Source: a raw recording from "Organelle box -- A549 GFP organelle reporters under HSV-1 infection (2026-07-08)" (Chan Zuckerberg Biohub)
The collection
Live A549 human lung adenocarcinoma cells, each well carrying one GFP-tagged organelle marker, are filmed uninfected or with mCherry-tagged herpes simplex virus 1 (HSV-1), so that organelles, cell shape, nuclei and viral signal can be followed together. For this marker there are 32 infected fields (wells B3, C3) and 18 uninfected fields (A3, D3).

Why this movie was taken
It is one infected field among many (MOI 3), not chosen for what it shows. Top left: GFP-TOMM70, mitochondrial outer membrane, maximum projection that may not span the whole cell depth. Top right: label-free phase reconstructed from brightfield, one plane. Bottom left: the virus's mCherry, which fills infected cells, one plane. Bottom right: Hoechst (DNA), one plane. Spinning-disk confocal; 7 frames, at 0, 3, 6, 9, 12, 15 and 18 h after virus was added; 0.351 µm per pixel. Fluorescence has gamma 0.7 and fixed contrast, and the brightest parts can saturate. Bleaching, drift and focus are uncorrected. Cells can move, divide or detach unseen between frames.

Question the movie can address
Over 18 h after virus is added, what, if anything, changes in the mitochondrial marker, cell shape, nuclei and viral signal, and when, compared with uninfected fields?

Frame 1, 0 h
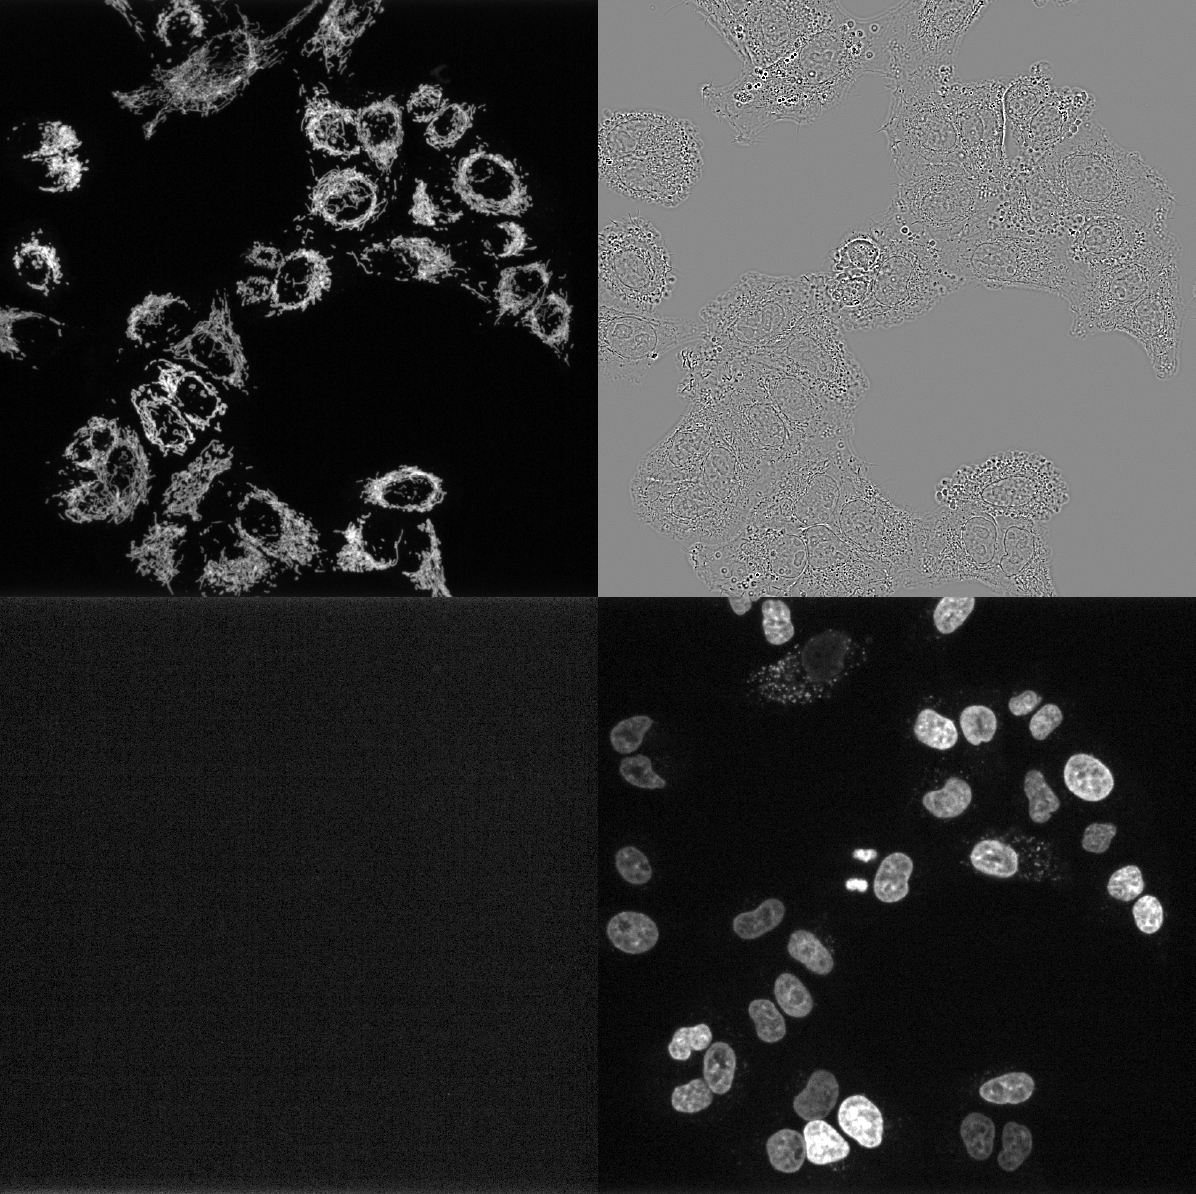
A549 cells, a lung adenocarcinoma epithelial line, are growing here as flat, cohesive islands with open space around them. TOMM70 is an import receptor on the mitochondrial outer membrane, so GFP-TOMM70 outlines the organelles that supply ATP, buffer calcium and host antiviral MAVS signalling. HSV-1 is known from other work to fuse with the cell, send its capsid along microtubules to a nuclear pore and release its DNA into the nucleus. There it transcribes its genes in a cascade, replicates in compartments that displace host chromatin, and shuts down host gene expression. At MOI 3, about 95% of cells should receive infectious virus if particles land at random. The experiment asks whether and when mitochondria, shape and chromatin change as viral expression rises.

At 0 h the cells give a pre-expression baseline. mCherry is at background, as expected before viral genes have been made into protein, so it cannot show which cells have taken up virus. Mitochondria form threads and short rods, densest around the nuclei and thinning toward the edges. Nuclei are mostly smooth ovals with textured chromatin, some indented or lobed. One rounded cell is finishing mitosis, with two compact chromosome masses and mitochondria already shared between the daughters. One large spread cell has a dim nucleus and cytoplasmic Hoechst puncta, probably dye held in lysosomes. A few cells bordering open space already carry fringes of blebs or vesicles, so blebbing alone is not a sign of viral expression here.

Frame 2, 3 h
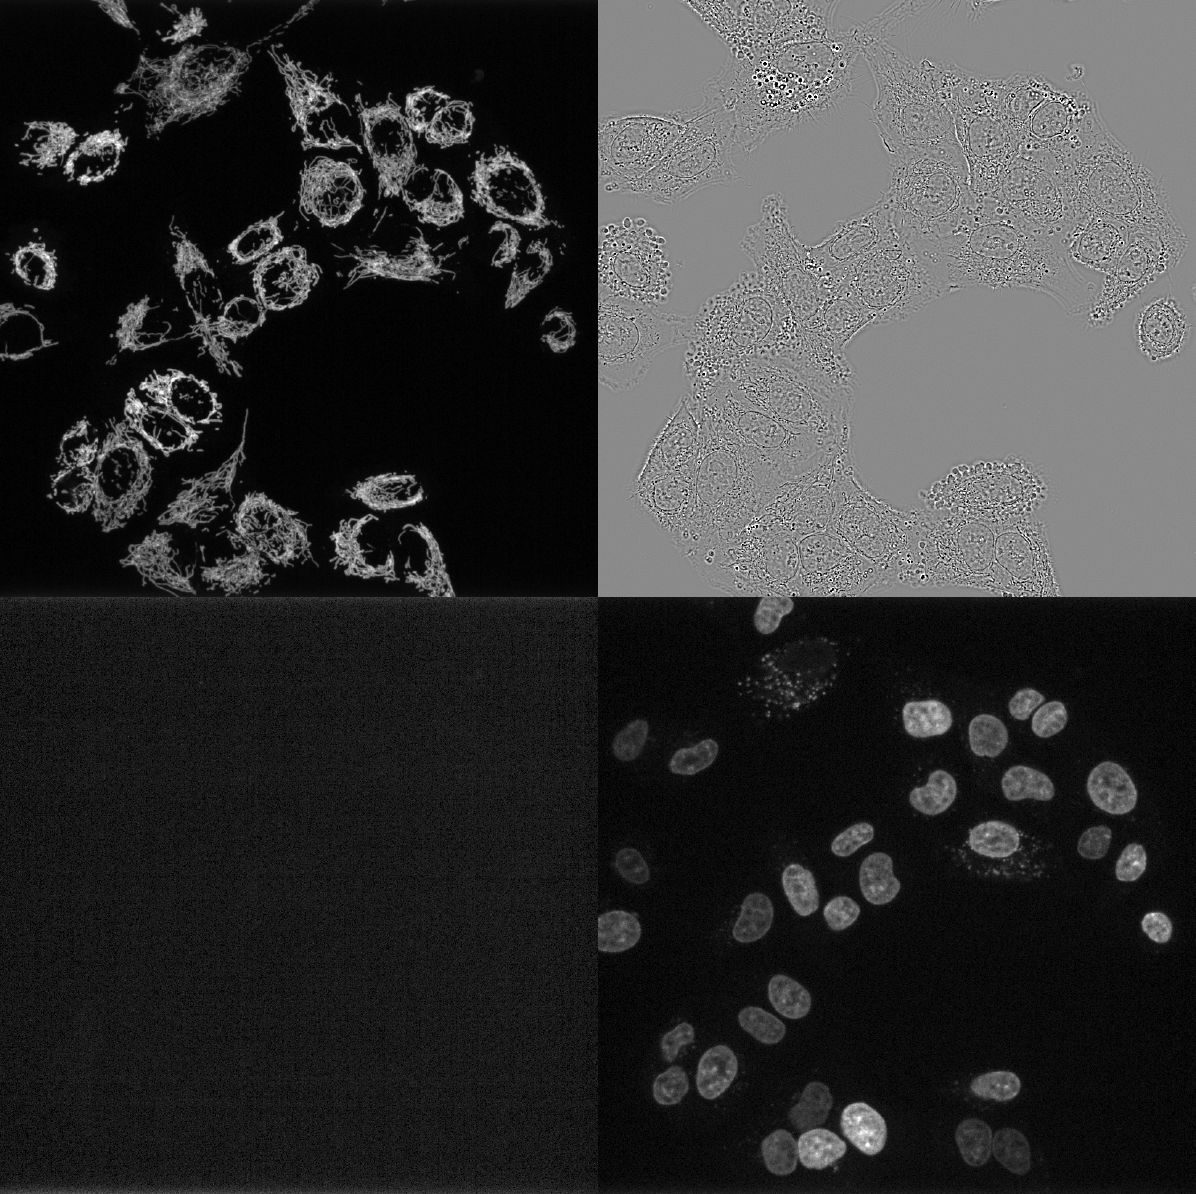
The cells are still behaving like a motile, growing epithelium, but their mitochondria are lengthening before any viral expression is visible. mCherry remains at background, although genomes could already be in nuclei: in other work HSV-1 reaches the nucleus and starts immediate-early transcription within a few hours, and a reporter needs further time to be made, mature and accumulate.

Threads now extend toward the edges of several cells, and free mitochondrial ends per unit length have fallen by about a quarter. Two other infected fields also fell, while three uninfected fields stayed level or rose, so this may be an early response to virus; elongated, branched mitochondria are reported in HSV-1-infected cells of other lines (PMC9262197). Altered fission or fusion is a guess.

The dividing cell has probably completed mitosis, since two small, decondensed interphase nuclei, each ringed by mitochondria, now lie on either side of its indented neighbour. Cells have also migrated: one of a pair at the island's outer edge now stands alone and compact, while the far pair has rearranged side by side. Nuclei keep textured chromatin. Their Hoechst has dimmed to about 60%, somewhat more than in uninfected fields (69–95%), but dye loss and focus could contribute. Some cells show more prominent vesicles or blebs, of unclear cause.

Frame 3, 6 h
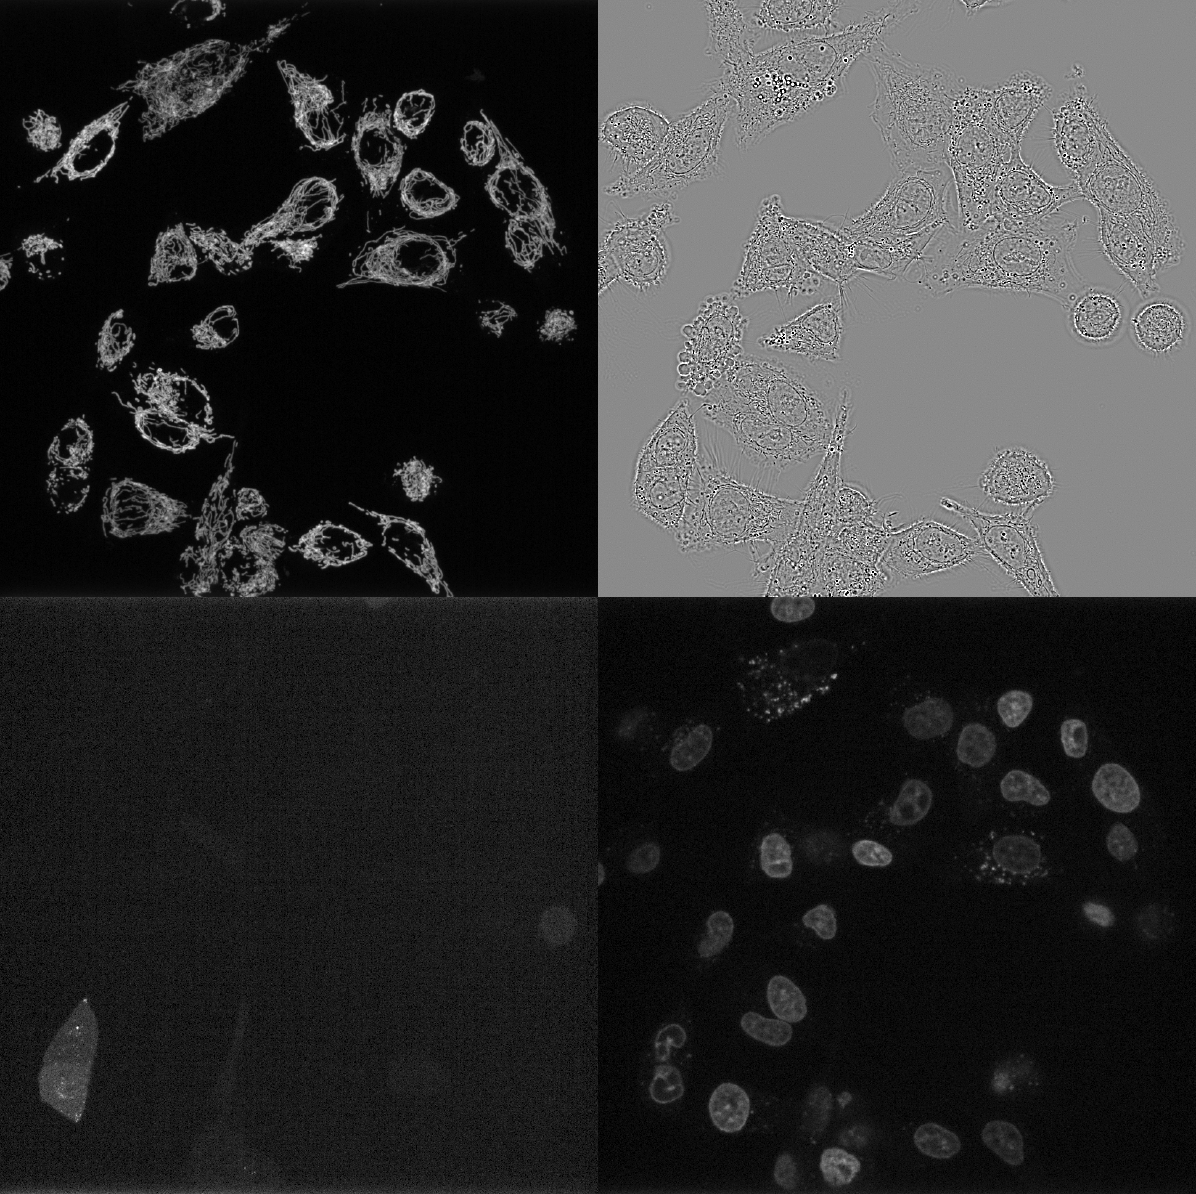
Viral gene expression has become detectable, but unevenly. One compartment at the island's edge is clearly filled with mCherry, while several other cells, including rounded ones, are only just above background. Cells probably received different genome doses or started transcription at different times.

The brightest compartment is two tightly joined cells rather than one binucleate cell: the lower half is already brighter than the upper, with a step between the two nuclei, so reporter is not mixing freely. Both nuclei have dark interiors and chromatin pushed to the rim, which fits replication compartments displacing host DNA (PMC6832731). Their mitochondria are short and sparse, but they were already sparse at 3 h.

Elsewhere mitochondria remain long threads, so there is no general fragmentation. The island has loosened: gaps have opened, some cells have drawn out processes, and three cells in the open space are round, with compact mitochondria and no clear mitotic chromosomes. Three uninfected fields instead close their gaps over the same 6 h, so this loosening is probably part of the infection response, though single-cell motility could contribute.

Several nuclei with little mCherry also have dark interiors, so nuclear remodelling may precede detectable reporter, although nucleoli look dark too. Hoechst has fallen to about a quarter of its starting level, against 56–87% in uninfected fields.

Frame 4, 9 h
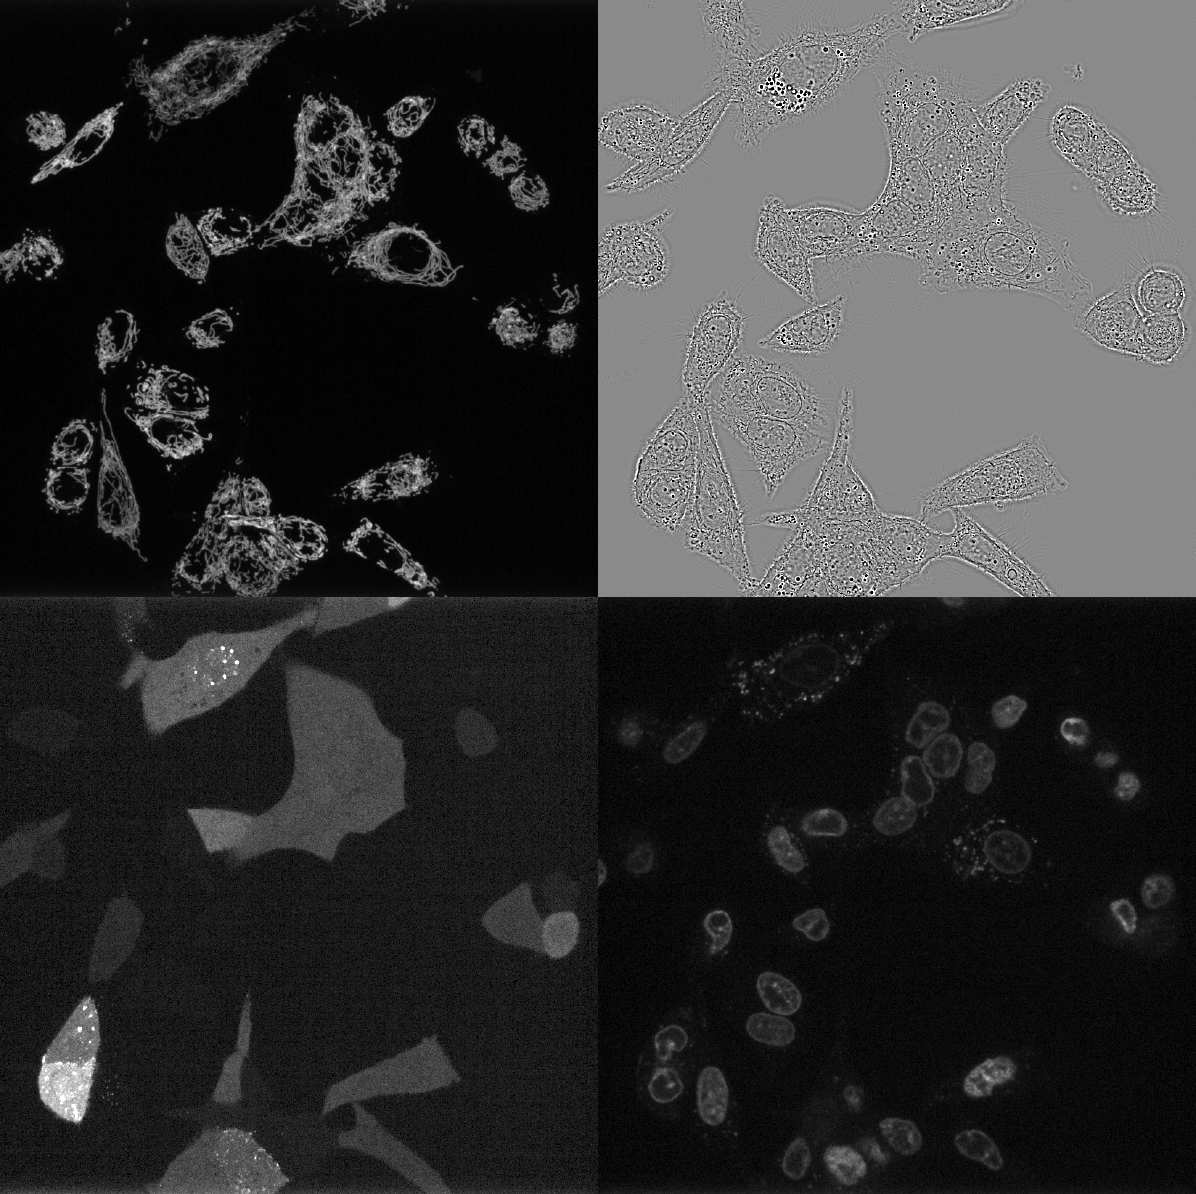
Viral expression has now spread through much of the population, and infected cells appear to be fusing. The island's central cells, separate at 6 h, share one even mCherry pool around about five nuclei, with mitochondria interwoven between them and no clear internal borders. That fits a syncytium, probably made by viral glycoproteins joining plasma membranes; mixing would also carry reporter into cells that made little. A brighter cell still meets it at a sharp border, so contact alone does not equalise mCherry. The first-positive pair likewise keeps its bright/dim boundary, now steeper, and its chromatin remains rimmed, as it is in more nuclei elsewhere.

In the large upper cell, mCherry forms about nine bright foci inside the Hoechst-rimmed nucleus, apart from the phase-dark vesicles and Hoechst puncta in its cytoplasm. They could be viral protein collecting in the nucleus, but their content is unknown.

Long mitochondria persist in the syncytium, while some positive cells toward the lower edge have shorter ones, so mCherry does not predict fragmentation. Shape changes run both ways: at least one rounded cell has probably respread and the blebbing cell smoothed, while spread cells at the island's right edge have drawn into a compact capsule. The capsule's upper cell is faintly mCherry-positive; the rest of it and several other cells remain negative.

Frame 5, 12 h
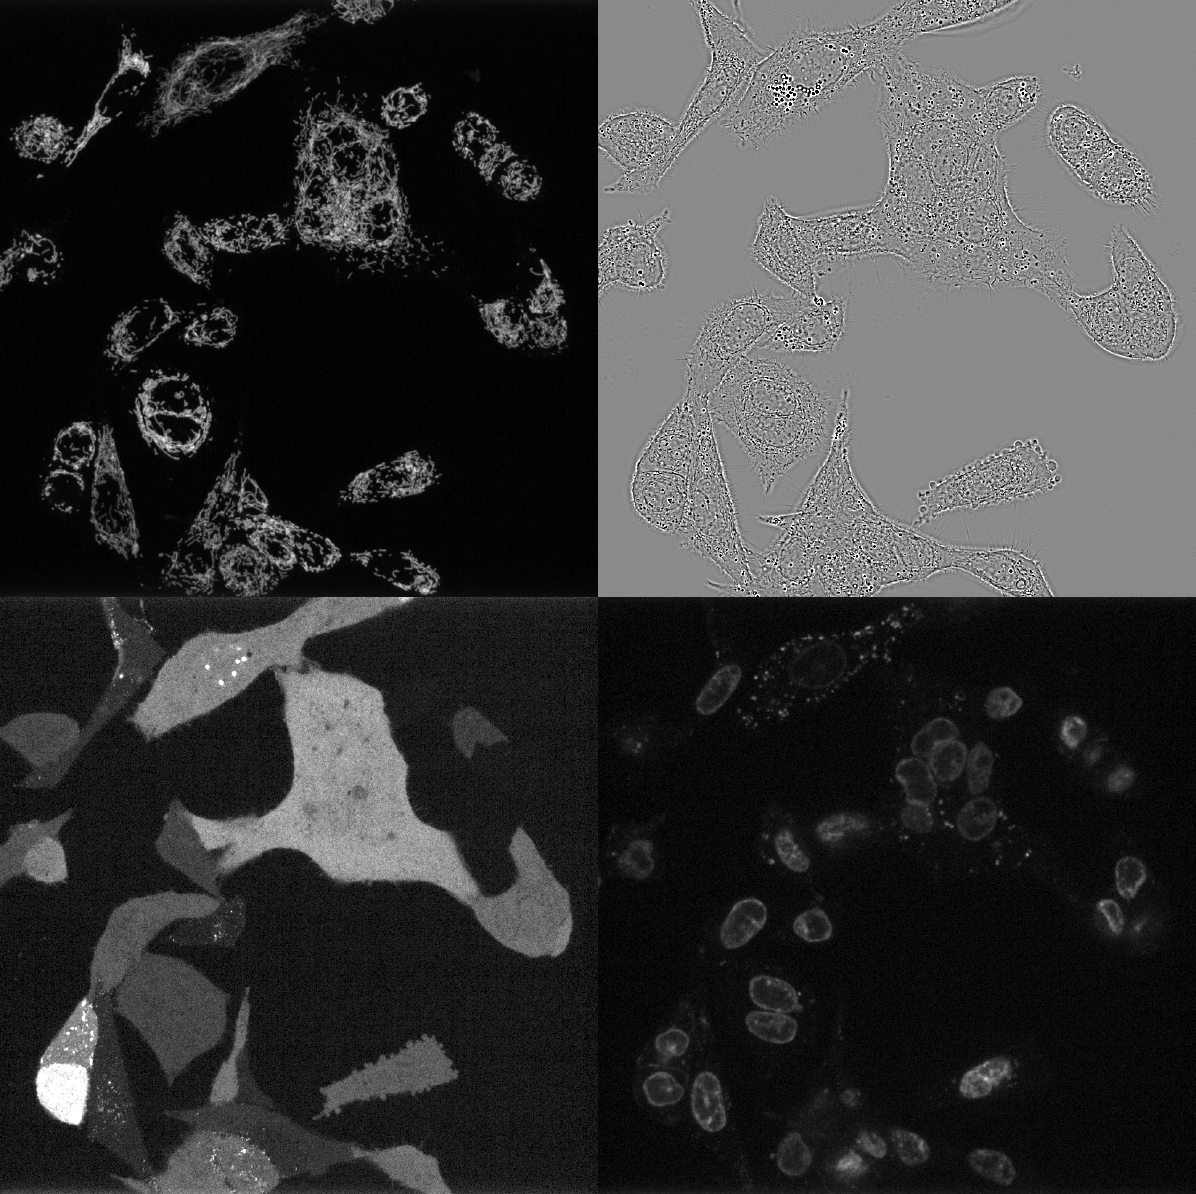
Cell fusion is advancing alongside viral expression, which now reaches most cells. The large spread cell beside the central syncytium, mCherry-negative at 9 h, has joined it: its nucleus has moved to the others, its Hoechst-positive puncta are scattering, and mCherry fills its former territory at the syncytium's level. Mixing therefore carries reporter and organelles, though the overall brightening also suggests new synthesis. The three cells to the right, unequal at 9 h, now form one nearly even, three-nucleus compartment, with a sharp border against the central syncytium. The bright neighbour on the left arm now matches the syncytium, but rising expression could bring two separate cells to the same level, so this match alone does not show fusion.

Mitochondria crowd around the clustered syncytial nuclei, probably gathered by merged microtubule systems. The spread cell's long threads have given way to short rods, so its network fragmented around the time it fused. Long threads persist in the upper large cell. In the newly positive two-nucleus compartment, mitochondria encircle both nuclei and chromatin has become more rimmed, fitting replication compartments.

One positive cell has lost its neighbour contact and bleb-lined its edges. The same cell was fringed with blebs at 0 and 3 h, before any reporter, and uninfected cells can look alike, so this is not specific to infection or death. In the capsule-shaped group only the upper cell is clearly mCherry-positive.

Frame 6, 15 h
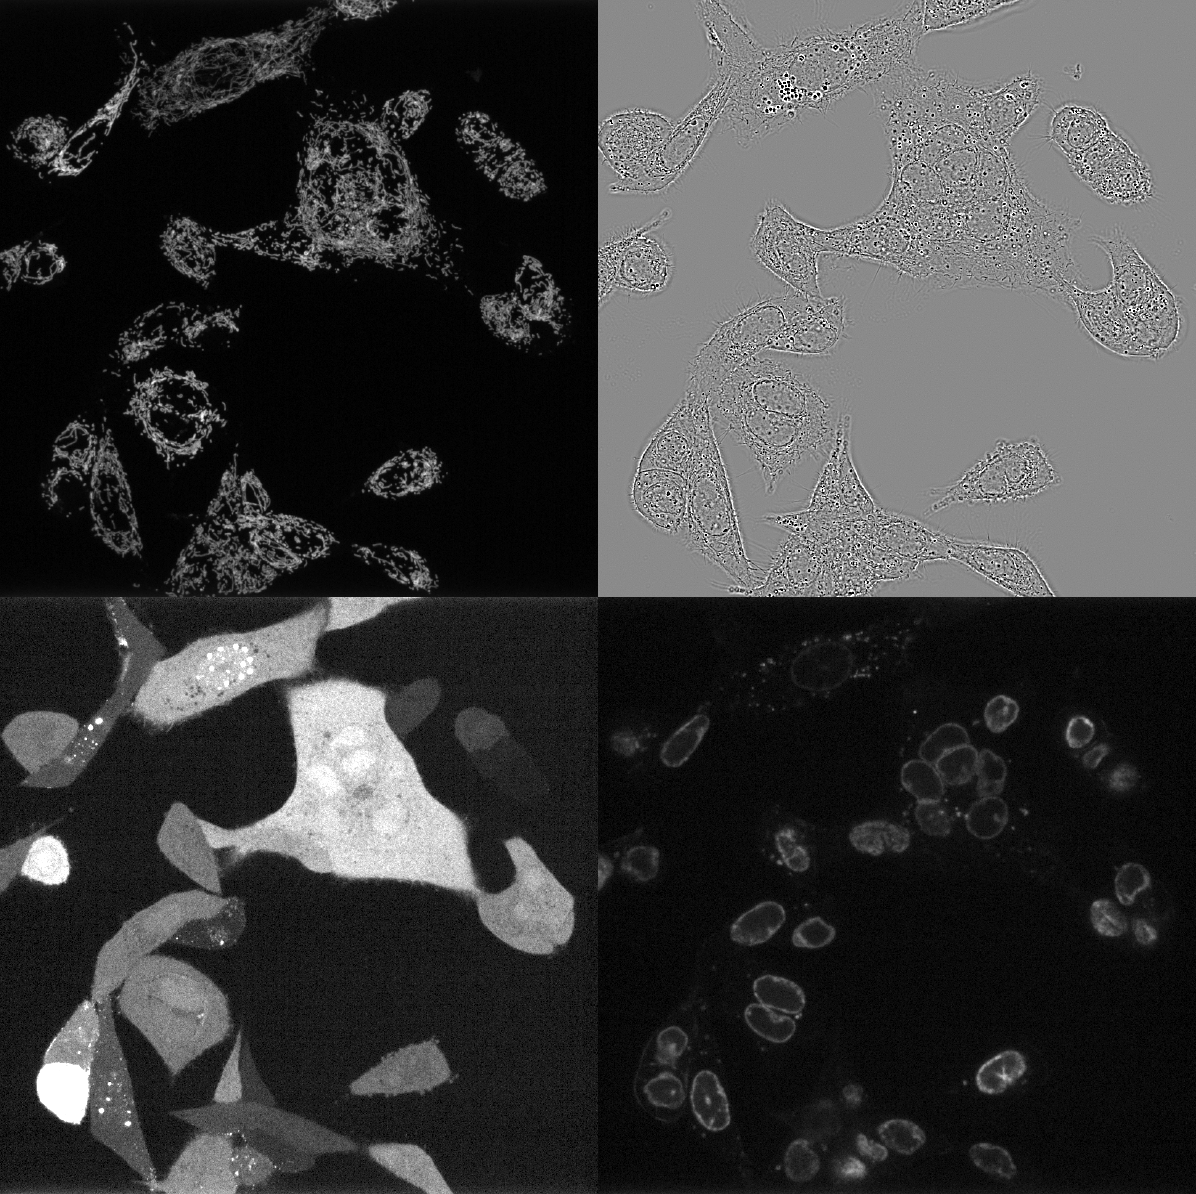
Infection is now deepening inside cells already expressing the virus and reaching the last holdouts. The central syncytium brightens, and several of its nuclei now exceed the shared cytoplasm in mCherry, as does the two-nucleus compartment, where nuclei are about 1.2 times the cytoplasm after being equal at 12 h. Because other nuclei do not, nuclear state may matter, perhaps greater accessible volume or retention once host chromatin is displaced, although one optical plane may cross nuclei differently. Chromatin rims are clearer there and in the small cell beside the syncytium, which has just become clearly mCherry-positive.

Fusion remains limited: a dimmer cell with its own nucleus and a sharp edge lies along the syncytium's left arm. It is probably the once-brighter neighbour, so its equal brightness at 12 h reflected matching levels rather than mixing. The upper large cell also meets a brighter neighbour at a border. In the capsule group, the upper cell has brightened slightly and the lower part is now just detectable.

Mitochondria between the paired nuclei have largely dispersed, yet long threads persist in the upper cell. That cell's mCherry foci have become larger and more numerous within its nucleus, and the elongated cell beside it and the lower-left spindle cell show nuclear foci too. They probably mark nuclear viral or reporter protein rather than lysosomal uptake. The blebbing cell has shortened, with fewer blebs, and remains attached.

